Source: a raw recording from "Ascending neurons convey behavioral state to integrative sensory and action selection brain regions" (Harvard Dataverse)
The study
The authors image axons of ascending neurons, which run from the fly's ventral nerve cord to the brain, while tethered adult female Drosophila behave on a spherical treadmill, spontaneously or after CO2 puffs. They ask what these neurons encode and where they project.

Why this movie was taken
It is one of 50 driver lines in a screen; different lines label different neurons and are not controls for each other. Top: side camera (grey), fly facing right, scale unknown. Bottom: simultaneous two-photon cross-section of the neck connective; cyan is OpGCaMP6f (calcium), red is tdTomato (activity-independent), whitish where both are bright. White outlines and magenta numbers (0, 1) are drawn axon ROI marks and can hide part of an axon. About 0.17 µm/pixel horizontally; vertical scale unknown. 300 frames at 30 frames/s, 0-9.97 s; the two-photon image updates only about 4.3 times/s and is held in between. No puff falls in the excerpt; one ended about 1.4 s before it. The panel is a noisy, compressed rendering, not dF/F, so small calcium changes may be invisible; black margins are probably padding or motion correction. The window was picked automatically from fluorescence traces.

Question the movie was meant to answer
What does the fly do, and does fluorescence in the marked axons change in relation to its behaviour?

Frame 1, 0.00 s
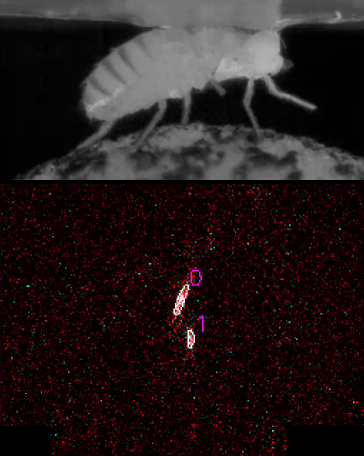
Ascending neurons have cell bodies and dendrites in the ventral nerve cord, the fly's counterpart of a spinal cord, where leg circuits and limb sensory signals converge. Their axons climb through the neck connective and tell the brain what the body is doing. When such an axon fires, voltage-gated channels admit calcium and OpGCaMP6f brightens within a fraction of a second, then fades more slowly. tdTomato does not follow calcium, so a change shared by both markers would point to axon movement rather than spiking. The experiment asks whether the two axons labelled by R87H02-Gal4 signal a particular behaviour, such as walking, resting or grooming, in a fly whose legs remain free to turn the ball.

The fly is standing on the ball with several legs planted, while one foreleg reaches forward, clear of the surface, and what is probably a middle leg is held up under the thorax. This could be a step in swing or a held posture; a single frame cannot decide. Inside both outlines the axons show mainly tdTomato, with little distinct OpGCaMP6f, which suggests low calcium, although the outlines cover much of these thin profiles. The CO2 puff ended about 1.4 s earlier, so lingering arousal is possible.

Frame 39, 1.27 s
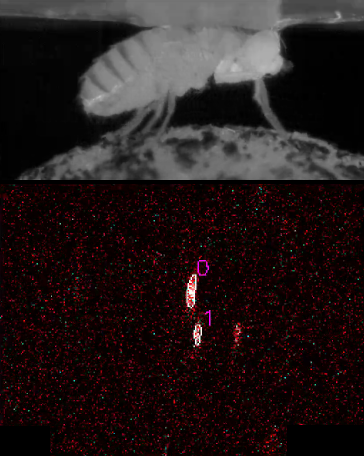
The fly finishes a flurry of quick steps and settles into a near-still stance. The extended foreleg is down by about 0.07 s and a foreleg swings again near 0.10 s and 0.33 s, so the limb in the air at the start was probably in swing rather than held. Up to about 0.35 s the legs roll the ball tailward at its crest, as in forward walking, while the camera-facing side of the ball moves headward, as when a fly turns toward that side by roughly 30°. The ball then only drifts and the forelegs stay braced together. A hind leg stretches backward around 0.80–1.07 s and is drawn in again by 1.27 s, probably a postural adjustment.

Stepping probably pulls on the neck connective through thoracic muscle and body movement. Both axons are displaced together by 0.20 s, then hold steadier positions as the legs quieten. Unmarked tdTomato-bearing profiles beside them become visible from 0.43 s, probably because they have moved into the imaging plane rather than become active. Axon 1 looks slightly richer in OpGCaMP6f around 0.43–0.63 s and then poorer as the fly stands still, but this is within the flicker, so neither axon shows a convincing calcium response to the stop.

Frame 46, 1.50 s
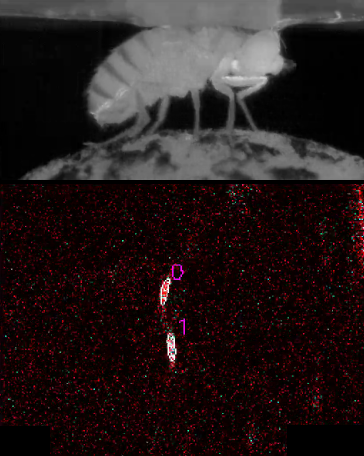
The fly breaks its stance with a push that quickly becomes a turn. The legs barely move until 1.30 s; then the crest of the ball and its camera-facing side slide tailward together, as in a forward push. By 1.47 s the camera-facing side moves about twice as fast as the crest, so the fly is now mainly rotating away from the camera, by about 20° in all. The forelegs flex and draw back beneath the head while the hind legs extend rearward; legs on the camera-facing side that push their feet tailward would drive such a turn. A leg that had been bunched with the hind legs, probably a middle leg, stands under the thorax at 1.50 s, consistent with a quick forward swing. The abdomen tip also draws downward and forward, probably as part of the postural change. Leg motor circuits in the ventral nerve cord probably drive this start; no puff triggers it here.

The connective image refreshes only at 1.50 s, when both axons have shifted together and the unmarked neighbour has left its former place, so leg effort probably moves the neck tissue again. Axon 0 remains mainly tdTomato-bearing; axon 1 shows a few OpGCaMP6f pixels, too few to establish a calcium rise. A response that follows movement onset might only appear in later updates.

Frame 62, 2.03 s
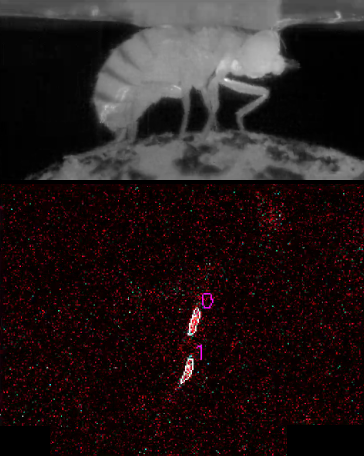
The fly steps in short bursts rather than with a steady gait, and it turns more than it advances. The ball barely moves until 1.67 s while one foreleg reaches forward and plants, then the other lifts clear in swing. By 1.77 s both forelegs are down. The ball then moves tailward to 1.87 s, faster on the camera-facing side than at the crest, so the fly rotates a further 20° or so away from the camera with a little forward progress. Meanwhile the middle legs swing up behind the forelegs and a hind leg is left trailing. After a brief hold, the ball moves tailward again by 2.03 s; the middle legs sweep back in a power stroke, and the hind legs are brought under the curled abdomen. Leg motor circuits probably start and stop propulsion repeatedly.

Both axons shift and tilt together at the 1.77 and 2.03 s views, consistent with movement of the connective. They remain mainly tdTomato-bearing, and axon 1's few OpGCaMP6f pixels do not build up. About half a second into stepping, no calcium rise is evident, though a small one could be hidden.

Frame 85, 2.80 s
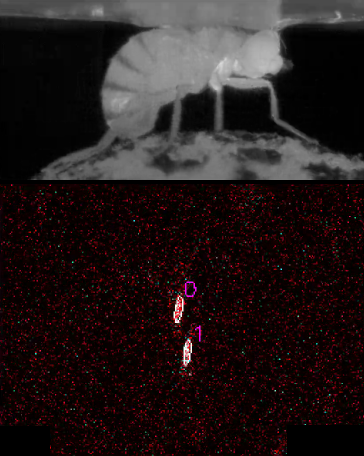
The fly walks forward while turning toward the camera, then pauses and probes with one foreleg. A foreleg swings out at 2.07 s and again at 2.17 s. Until about 2.37 s the planted forelegs are drawn tailward while the foot of a probable middle leg travels headward with the camera-facing side of the ball. Feet moving in opposite directions are what a curved path needs; the turn reaches about 30°. The ball then almost stops. A foreleg lifts at 2.40 s, dips, touches or nearly touches the ball at 2.57 s, lifts again, and is planted by 2.70 s. In freely walking *Drosophila* a swing lasts only tens of milliseconds (PMC3545443), so these repeated reaches probably are a search for footing. The other visible legs stay planted, and the ball drifts slowly tailward from about touchdown.

Both axons shift and become more upright at 2.30 s, while unmarked neighbours leave or enter the plane, again pointing to connective movement. They move less during the pause. Axon 0 remains mainly tdTomato-bearing. Axon 1 carries somewhat more OpGCaMP6f relative to tdTomato inside its outline than during the earlier stance and halting start, a possible slow calcium rise; the signal just outside the outline does not confirm it.

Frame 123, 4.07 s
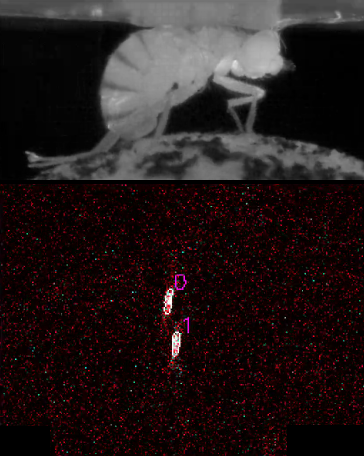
The fly swings its heading away from the camera in short pulses once the probing foreleg bears load. Between 2.80 and 3.00 s the camera-facing side of the ball rushes tailward about twice as fast as the crest, a turn of about 30° with very little advance, as that foreleg is drawn back beneath the head. A foreleg lifts again at 3.10 s, and small turns in alternating directions follow, with slight forward progress. The fly nearly stops around 3.47–3.60 s with legs, probably including a middle leg, planted under the thorax. A second turn of about 25° away from the camera runs to 3.80 s, sweeping these legs back and leaving the forelegs sharply flexed; the ball then barely moves to 4.07 s. The hind legs are mostly stretched rearward, probably bracing the body as well as pushing. In other work, flies that pivot like this shorten strides on the inside of the turn (PMC12778575).

Both axons drift together, and two unmarked profiles bearing tdTomato appear beside them at 3.87 s but vanish at the next update, again fitting movement of the connective through the imaging plane. Axon 1 still looks richer in OpGCaMP6f than in the first still stance, most so around 3.60 s, but the narrow outline covers much of it. The change outlasts single bursts and pauses, so at most it is a slow one.

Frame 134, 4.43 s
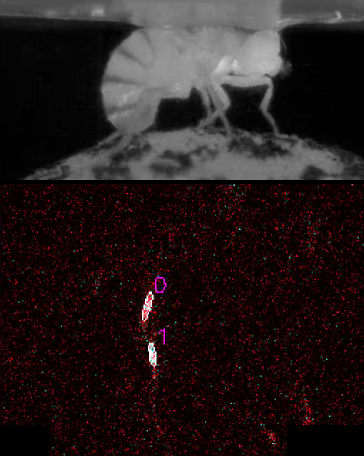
The fly leaves its stance with a fast turn toward the camera. The camera-facing side of the ball begins to creep headward around 4.20 s and reaches about 300° per second by 4.40 s, while the crest hardly moves, so the ball spins under the fly rather than rolling forward or back. About 40° has been turned by 4.43 s. The rear legs begin to move at 4.30 s. By 4.37 s a leg, probably a middle leg, stands upright beneath the thorax as a hind leg lifts, and planted feet then move headward. By 4.43 s the legs under the abdomen have been brought beneath the thorax and one foreleg has opened from its sharp bend to plant ahead of the head. Leg motor circuits probably drive the two sides differently, with camera-side legs pushing headward in stance.

Both axons are displaced together at the 4.30 s update, axon 1 tilts the other way, and unmarked tdTomato-bearing profiles appear, again pointing to connective movement. Axon 1 shows some OpGCaMP6f pixels while axon 0 stays mainly tdTomato-bearing. This could be a small calcium rise, but it is a single update held through 4.43 s, partly hidden by the outline, so it does not yet tie axon 1 to the turn.

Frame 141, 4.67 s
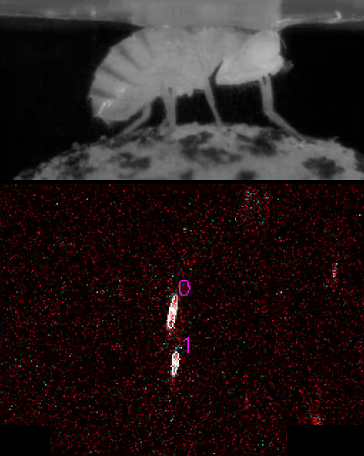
The fly completes its turn toward the camera. From 4.43 to 4.60 s the camera-facing side of the ball keeps moving headward while the crest moves much less, so this is rotation in place; no backward roll of the ball is detectable. The turn slows from about 250° per second and adds nearly 40°, for roughly 80° since 4.2 s. Planted feet on the ball travel headward while a foreleg lifts clear ahead of the head at 4.47 s and one is airborne again at 4.53 s. Headward stance strokes by camera-side legs, with forward steps on the far side, would produce this pivot, although the sides cannot be assigned for every leg. The abdomen starts to uncurl and lift by 4.60 s, then the fly stands with its legs spread. Leg motor circuits have probably switched from the earlier turns away from the camera to an opposite left–right asymmetry.

At the only new connective update, 4.53 s, both axons shift together and unmarked profiles change, again fitting tissue movement. A few OpGCaMP6f pixels now lie beside the top of axon 1, and its content has not grown beyond the previous update, so the possible rise is not tied to the turn. A later response could still appear.

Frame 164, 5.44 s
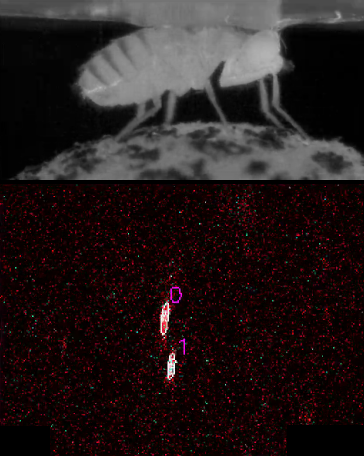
The fly stays standing after its turn while its abdomen keeps uncurling. Between 4.67 and about 5.07 s the abdomen rises and stretches rearward, then holds that posture. Abdominal motor neurons are probably relaxing the curl by shifting the balance between ventral and dorsal muscles. The legs make small adjustments, with a middle leg changing its stance early on. The camera-facing side of the ball creeps headward by a few degrees between 4.93 and 5.07 s, carrying a planted foot with it, which suggests a last small turning push or a shift in the body's load rather than another step.

Both axons shift together as the abdomen extends, and an unmarked profile to one side disappears, consistent with trunk muscles moving the connective. Axon 0 remains mainly tdTomato-bearing. Axon 1 keeps about the OpGCaMP6f content it had around the turn and, inside its outline, still looks richer than in the first still stance. Standing alone therefore does not explain its level. A slowly decaying calcium signal is possible, but so is a changed sampling of the axon as the connective settled elsewhere.

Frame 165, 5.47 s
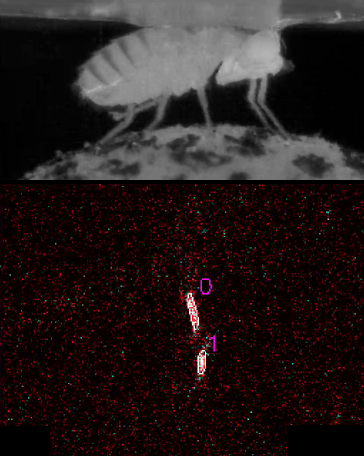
The fly ends its stance with an abrupt push that rolls the ball forward and sideways. Within a single video frame the crest of the ball moves tailward by about 3° and its camera-facing side rolls downward by about 5°, as when planted legs shove the body forward and away from the camera. The planted feet travel with the surface: the forelegs fold back beneath the head and the supporting leg under the thorax swings from slanting forward to nearly upright. One hind leg has left the ball and is tucked up under the abdomen, so the other legs share the power stroke while this limb is in swing or being repositioned. Leg motor circuits have probably switched abruptly from holding posture to propulsion. Whether steps follow cannot be told yet.

Both axons jump sideways together in the new connective update, and axon 0 tilts the other way, probably because thoracic effort at the push pulls on the neck. tdTomato still dominates axon 0. The few OpGCaMP6f pixels near axon 1 lie mostly beyond its ends and resemble earlier flicker, so no calcium rise is evident at the start of this push; a slower response would need later updates.

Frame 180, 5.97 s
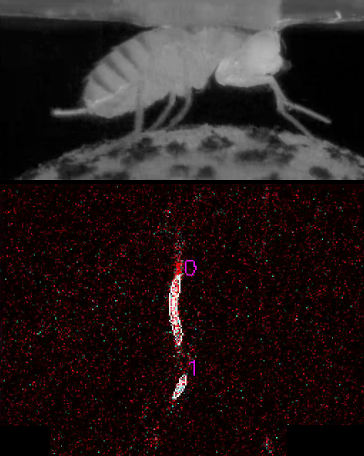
The fly makes a small forward step, stands almost still, then spins rapidly toward the camera. One foreleg swings out ahead at 5.50–5.54 s and is planted again by about 5.60 s. A hind leg stretches rearward off the ball at 5.74 s and is back down by 5.80 s, while the ball barely turns, so this is probably a repositioning rather than a power stroke. From about 5.83 s the camera-facing side of the ball accelerates headward while the crest moves less, a turn of nearly 40° by 5.97 s that is faster than the turn after 4.2 s. A foreleg and a hind leg are airborne at opposite ends of the body and the other legs have regrouped, as rapid stepping in a pivot requires. The abdomen dips slightly but stays largely extended.

Both axons shift together at 5.74 s. Axon 1 then looks paler, with some OpGCaMP6f, but its narrow outline prevents a firm reading. By 5.97 s axon 0's profile is much longer, with tdTomato clearly visible beyond its outline, and axon 1 lies farther away. A calcium rise would not lengthen the tdTomato profile, so the connective has probably bent or moved during the scan, alongside the abrupt body movement.

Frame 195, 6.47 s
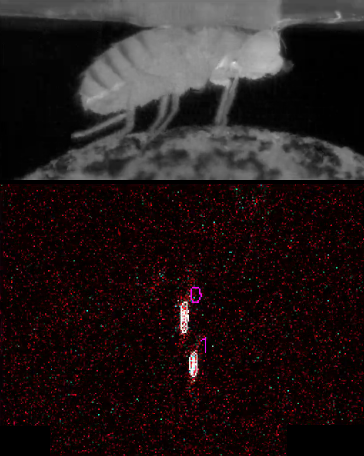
The fly completes its fastest turn, then swings partly back and pushes forward. The camera-facing side of the ball keeps moving headward, at 400–460° per second near 6.0 s, and stops by about 6.13 s, which takes the turn toward the camera to roughly 95°. The crest never rolls headward, so this is a pivot and not backing. By 6.00 s the hind leg that was stretched rearward off the ball has planted; forelegs lift at 6.03–6.07 s while a probable middle leg reaches forward under the thorax, and by 6.14 s a leg there is sharply flexed off the surface. From 6.13 to 6.30 s the fly rotates about 20° back away from the camera as the planted forelegs are drawn rearward. It then rolls the ball forward until a hind leg trails off the surface.

Axon 0 returns to a short profile at 6.20 s, supporting transient connective distortion at 5.97 s. A diffuse neighbour carrying both markers appears, then fades, also fitting tissue movement. Axon 1 looks richest in OpGCaMP6f at 6.20 s, just after the turn, but less so by the next update. One update in moving tissue, not matched just outside the outline, cannot establish a calcium response; axon 0 remains mainly tdTomato-bearing.

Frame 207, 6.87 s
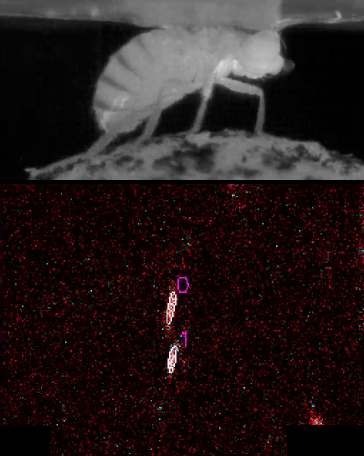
The fly keeps moving forward and its legs recover and push in turn, but the burst ends as another quick turn. The trailing hind leg is drawn in under the abdomen by 6.54 s and a hind leg is stretched off the ball again at 6.60 s, while the planted forelegs slant farther back as the ball rolls slowly forward. Between 6.67 and 6.80 s the camera-facing side of the ball rushes tailward about twice as fast as the crest, a turn of about 25° away from the camera with slight forward progress. A foreleg swings ahead by 6.74 s and reaches its farthest by 6.77–6.80 s. By 6.87 s both foreleg feet have moved back with the surface, consistent with a new power stroke. The abdomen starts to curl down again, as it did in the first stepping bursts.

Both axon profiles shorten, tilt and crowd together at 6.67 s, then lengthen and separate by 6.87 s, probably as the connective deforms with stepping. A tdTomato-bearing neighbour enters at the edge. Axon 1's outline hides nearly all of it at 6.67 s. By 6.87 s tdTomato dominates axon 0, and no further OpGCaMP6f rise accompanies the forward bout in axon 1.

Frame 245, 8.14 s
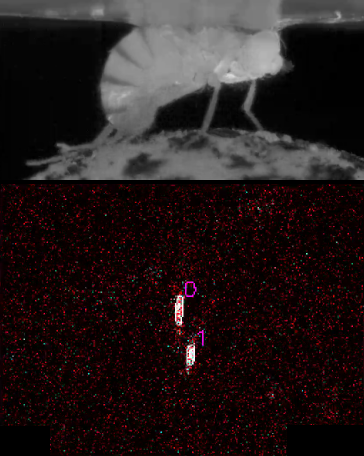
The fly advances slowly while its heading swings back and forth. Until 7.07 s the ball drifts only slightly. A foreleg swings at 7.17 s during a turn of about 20° away from the camera, which reverses to about 13° toward it by 7.33 s and then to about 25° away by 7.57 s. By 7.30 s a hind leg trails off the ball and another leg, probably a middle leg, stands under the thorax; by 7.50 s both forelegs have folded back beneath the head. After a pause, a quick turn of about 15° toward the camera at 7.70–7.80 s ends with one foreleg swinging out ahead, and the other, planted foreleg is swept back to 7.94 s. The ball is then nearly still to 8.14 s while a hind leg remains outstretched. Leg motor circuits probably alternate the side that pushes harder. The abdomen stays curled.

Both axons shift and tilt as neighbouring profiles appear and vanish, again fitting connective deformation. Some OpGCaMP6f appears inside both outlines at 7.50 s, but tdTomato dominates axon 0 again by 7.94 s. Axon 1 stays at about the same slightly raised OpGCaMP6f level through each change of direction, so no single bout shows a convincing calcium response, though a weak one could be hidden.

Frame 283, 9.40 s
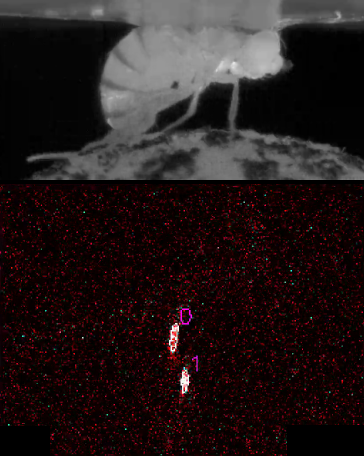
The fly turns toward the camera, then walks forward while turning back the other way. Between 8.23 and 8.50 s the camera-facing side of the ball moves headward by about 30° and the two planted foreleg feet slide in opposite directions: one is drawn tailward while the other is carried headward, until both stand together beneath the head. Opposite strokes on the two sides are the mark of a turn in place. A probable middle leg comes down under the thorax by 8.57 s. From then to 9.00 s the ball rolls forward and turns about 35° away from the camera. By 8.77 s the trailing hind leg has been drawn in under the abdomen, and by 8.97 s a hind leg is stretched off the ball again and a foreleg has planted well ahead. That foreleg then acts as a power-stroke leg: its foot travels tailward and the limb is nearly upright by 9.40 s, as the fly turns a further 25° or so away.

At 8.77 s the two axons crowd together, axon 1 shortens and tilts, and a tdTomato-bearing neighbour enters at the edge; all this is undone by 8.97 s. Similar crowding accompanied stepping at 6.67 s, so the connective may deform in a repeatable way. tdTomato dominates axon 0, and axon 1, largely hidden by its outline, shows no OpGCaMP6f build-up during these bouts.

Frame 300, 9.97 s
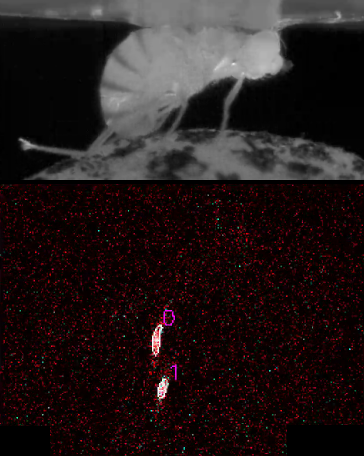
The fly ends its stride with another quick hind-leg recovery, then flicks its heading toward the camera and stands. By 9.50 s the trailing hind leg has been drawn in under the abdomen, and by 9.60 s a hind leg is stretched off the ball again. The planted foreleg slants back beneath the head over the same time, finishing its power stroke. Between about 9.67 and 9.80 s the camera-facing side of the ball jumps headward, a turn of nearly 20° with a little forward roll, while the foreleg's foot near the crest hardly moves and the hind leg extends farther rearward. After 9.80 s the ball is almost still. Leg motor circuits are probably holding or adjusting posture by then, as in earlier pauses.

At 9.50 s axon 0 lengthens and the axons separate, so hind-leg recovery does not always crowd them together. They return by 9.67 s, then shift and tilt together at 9.97 s. Axon 0's OpGCaMP6f content is unremarkable there. Across forward steps, turns and pauses, neither axon shows a convincing calcium change locked to one behaviour here; a slow rise in axon 1 after the first stance remains possible, and weak signals could still exist in the quantified traces.

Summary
Leg motor circuits in the ventral nerve cord drive stepping, and ascending axons can report body state to the brain. If the labelled axons fired strongly, calcium entry should raise OpGCaMP6f relative to tdTomato. The fly finished a flurry of steps and stood nearly still until about 1.3 s. It then moved in short bursts that combined slow forward progress with turns, and probed with a foreleg that planted at about 2.70 s. Two fast pivots toward the camera stand out: roughly 80° at 4.2–4.6 s, and roughly 95° at 5.83–6.13 s. Between them it stood while its abdomen uncurled (5.44 s) and shoved itself forward and sideways (5.47 s). From 6.3 s it advanced slowly while its heading swung back and forth, ending with a brief turn at 9.67–9.80 s. The ball never detectably rolled backward. No puff fell in this window, so the later switches probably arose internally or from limb feedback. Throughout, both axons shifted and tilted together, probably because body movement deformed the connective; such deformation during behaviour is known in this kind of preparation (PMC6197219).

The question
The movie answers this partly. The behaviour is fairly clear: forward stepping (2.03–2.37, 6.30–6.67 s), turns away from the camera (2.80–3.00 s), pivots toward it (4.2–4.6, 5.83–6.13 s) and pauses (0.6–1.3, 4.7–5.4 s). Neither axon shows a convincing fluorescence change tied to any one of these. Axon 1 does carry more OpGCaMP6f relative to tdTomato inside its outline from about 2.2 s on than at 0.6–2.0 s, and looks richest at 4.30 and 6.17 s. That level persists through standing, and the light just outside the outline does not confirm it, so it is at most a slow rise with general activity and could be changed sampling of a moving axon. Axon 0 changes less. A large response locked to stepping or turning is unlikely, but a weak one is not excluded: outlines hide much of each axon, updates are sparse, and tissue moves. The movie cannot show that these neurons are silent, or what they encode.

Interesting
Most of the ball's motion is turning, not translation. The camera-facing side of the ball often moves two or more times as far as the crest, and at 8.17–8.43 s the two foreleg feet slide in opposite directions. In other work, flies pivot by shortening strides on the inside of the turn and sometimes reverse forward movement (PMC12778575). I am fairly sure of the turns, less sure which leg drives each. Ball tracking with leg pose from both sides would test whether axon signals follow turn direction.

Abdominal posture changes slowly: extended in the first stance, curled from about 1.5 to 4.5 s, extended again after the first pivot, and curled from about 6.8 s. It does not follow turn direction simply, since the second pivot began and ended with the abdomen extended. It could reflect effort, load or an independent posture program. Tracking abdomen angle and ball velocity over many bouts would separate these.

Limbs are sometimes held off the ball: the foreleg before 2.70 s, a hind leg at 9.97 s. The foreleg's repeated reaches look like a search for contact, but an awkward fit to the ball is possible. Varying ball height, or silencing leg proprioceptors, could separate these. The axons' shared shifts with stepping also need a tdTomato displacement check, including whether strain mimics calcium signals.

